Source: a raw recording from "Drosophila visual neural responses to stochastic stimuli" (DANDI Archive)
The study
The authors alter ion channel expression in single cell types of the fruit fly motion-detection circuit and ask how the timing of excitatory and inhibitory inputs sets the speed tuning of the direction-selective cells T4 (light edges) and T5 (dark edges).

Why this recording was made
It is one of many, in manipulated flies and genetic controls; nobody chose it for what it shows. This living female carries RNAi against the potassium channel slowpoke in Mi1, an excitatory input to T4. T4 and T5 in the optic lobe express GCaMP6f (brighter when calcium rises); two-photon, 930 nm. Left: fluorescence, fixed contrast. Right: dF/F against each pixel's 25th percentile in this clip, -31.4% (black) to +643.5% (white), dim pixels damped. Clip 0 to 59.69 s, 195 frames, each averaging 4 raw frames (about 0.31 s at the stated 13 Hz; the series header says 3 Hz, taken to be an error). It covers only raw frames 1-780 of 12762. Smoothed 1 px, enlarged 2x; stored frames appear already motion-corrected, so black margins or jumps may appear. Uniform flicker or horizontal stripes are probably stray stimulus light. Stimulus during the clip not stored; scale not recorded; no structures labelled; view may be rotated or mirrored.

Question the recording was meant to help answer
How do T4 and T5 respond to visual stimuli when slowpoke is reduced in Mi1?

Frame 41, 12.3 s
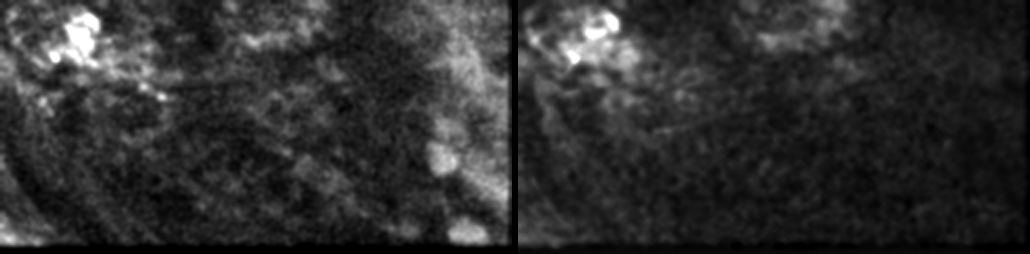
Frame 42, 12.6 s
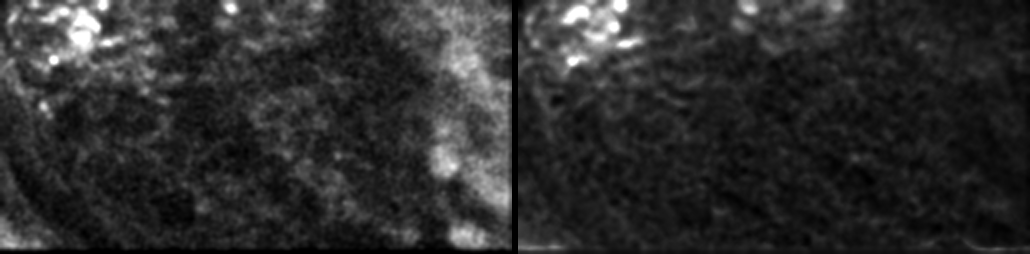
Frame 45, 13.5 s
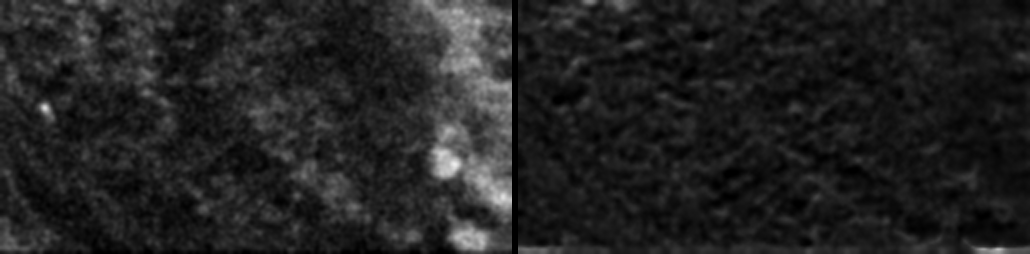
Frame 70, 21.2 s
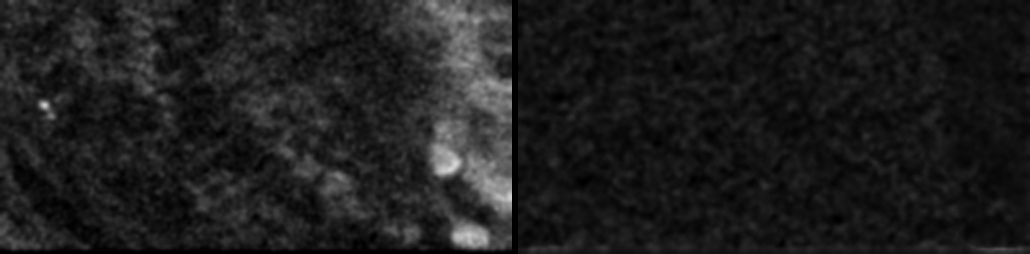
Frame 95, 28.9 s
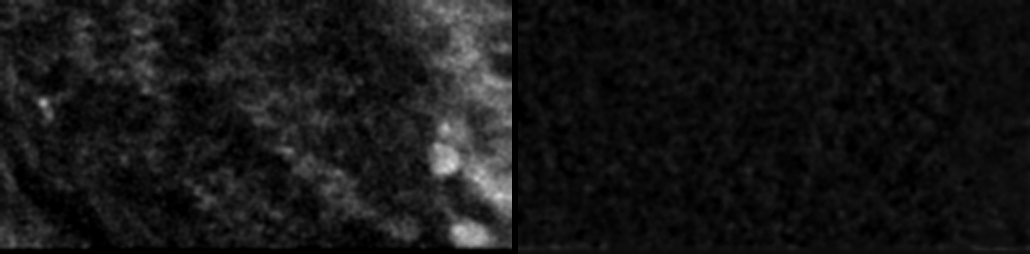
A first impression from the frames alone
Two adjacent stripes visible at rest divide the two directions of motion between them. At rest, two faint parallel stripes of labelled processes run side by side near this border. When the first bright-edge sweep ends here (12.3 to 12.6 s), the brightest group sits on the stripe nearer the dark gap. When the reversed bright-edge sweep starts here (33.8 to 34.2 s), the bright beads sit on the neighbouring stripe. Resting anatomy therefore seems to predict which direction activates a strip. From other work, opposite directions are represented in separate lobula plate layers. The inference is that these are two adjacent layers with opposite preference, so directional segregation survives reduced slowpoke in Mi1. This links the notes' 'largely different processes' to structure already present before any response.

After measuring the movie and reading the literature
Neighbouring fly brain layers prefer opposite motion directions
In one fly carrying RNAi against the slowpoke channel in Mi1 cells, two faint stripes visible at rest each responded mainly to one of two opposite edge directions, matching the textbook layering of the fly's lobula plate.

What cannot be settled comes first. This excerpt is 6% of the recording and holds one complete bright sweep per direction, so repeats over the full recording, layer markers and a comparison with a steady control could not be done. That slowpoke reduction spares direction segregation is therefore untested.

What is seen is solid in this fly. Before any response, two ridges stand side by side, 60 enlarged pixels apart with a valley between them. Outlines taken only from those early frames predict the later responses: one stripe rises 3.10 dF/F in the first bright sweep and 0.61 in the reversed one, the other 0.81 and 2.05. All 78 rows agree in each stripe, as do all ten resting bright spots, though rows are not independent. Two weaker sweeps, taken to be dark edges because background light falls after them, pair up the same way in 77 and 78 of 78 rows. The paired sweeps do travel in opposite directions, and the tissue moves far less than the stripe spacing.

The division is not absolute. The second stripe keeps 30 to 40% of its response in the other direction, the space between the ridges responds as well, and a fifth to a quarter of stripe pixels clip at the preferred peak. Averaging and smoothing cannot swap two stripes between sweeps, and clipping makes the preference look smaller.

Across depth the bands run up, down, down, up in picture terms, from fibre bundles to cell bodies. The best explanation is adjacent lobula plate layers with opposed preference; naming them A and B is inference.

Elsewhere the support is uneven. Response peaks fall on resting ridges in two of two other flies of this genotype, weakly in one of three flies of other genotypes, and not demonstrably in two. Bright and dark responses share pixels by sweep order in nine of ten comparisons in the other movies, with one tie. The lack of overlap between opposite bright sweeps, which I first counted as a repeat, is no better than chance.

Four T4/T5 layers, with opposed neighbours, are established (PMC8769539; PMC5047565), and assigning pixels to layers by anatomy has been used under another upstream block (PMC13211874). The source paper could not be opened. The observation is real, its layer reading is very probably right, and it is already known; only the claim about slowpoke goes beyond the evidence.

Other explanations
1. Depth shift or drift: quiet-epoch correlation 0.99, shift <=0.2 px, both ridges always visible. A brief z excursion within a sweep is not wholly excluded (response-frame correlations 0.90-0.97 include the response and light). 0.02.
2. Sweep order or adaptation instead of direction: dark sweeps repeat the pairing, and the truncated third bright sweep overlaps the first by 0.43 at the top 3%. The clip ends before it reaches the stripes, so no bright repeat exists in A or B. 0.03.
3. Lateral offset between two edges (retinotopy): both sweeps cross the field along y in neighbouring strips, and preference changes sign more than once across depth. 0.02.
4. Different neuropils (medulla M10, lobula Lo1): the same bands carry bright and dark responses, not expected of T4 or T5 dendrites alone (established knowledge; inference). 0.03.
5. Processing: averaging 4 raw frames blurs time by 0.31 s and 1 px smoothing cannot make 60 px stripes or swap them; the fixed-contrast panel was measured. Clipping shrinks the preference. Frame 38 is torn, but stripe peaks are at frames 41-42 and 112-113. 0.01.

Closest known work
Nearest, PMC8769539 (opened, passages): four anatomically distinguishable layers, A front-to-back, B back-to-front, C up, D down; opponency between adjacent opposed layers; A/B cells often diagonal. Same: opposed neighbouring layers in T4/T5 calcium imaging. Differs: single-cell tuning, a different question, no Mi1 RNAi.
PMC5047565 (opened, passages): T4/T5 terminals activated in specific lobula plate sublayers by cardinal directions. Differs: gratings, no resting-ridge test.
PMC13211874 (opened, passages): pixels assigned to layers A-D by anatomical location, then direction selectivity with C2/C3 blocked. Differs: other neurons and manipulation; selectivity was affected there.
PMC6797552 (opened, passages): chiasm anatomy, background.
PMC6361130, PMC5582866 (abstracts only): four subtypes and directions.
Maisak et al. 2013 is recalled, not opened. Left as new: only an instance in flies labelled Mi1 slowpoke RNAi, which is the expected outcome.

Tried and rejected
Results that went against the reading: zero overlap of strongest pixels in the two bright sweeps is no better than random displacement, so an earlier '5 of 5 movies' count is withdrawn. The resting-ridge test is not significant in other5 and other6, weak in other4. Over the whole field, same-direction bright and dark maps correlate weakly in the main movie (0.13, -0.01), and the two dark maps at 0.03; the negative cross-direction values are biased by choosing the most active pixels. First masks cut at the valley gave B a direction index of -0.13 with 70% of pixels, and placed the reversal of preference 17 px to the B side of the valley; an exact boundary match is not claimed. Valley and gap pixels respond too. A check's ridge null allowed any position; replaced by shifts in a check, whose shifts are autocorrelated and whose windows were drawn around responses. 
Needed but not possible here: repeats from the other 94% of the recording, neuropil stain or subtype driver, stimulus log, stable Mi1 control.

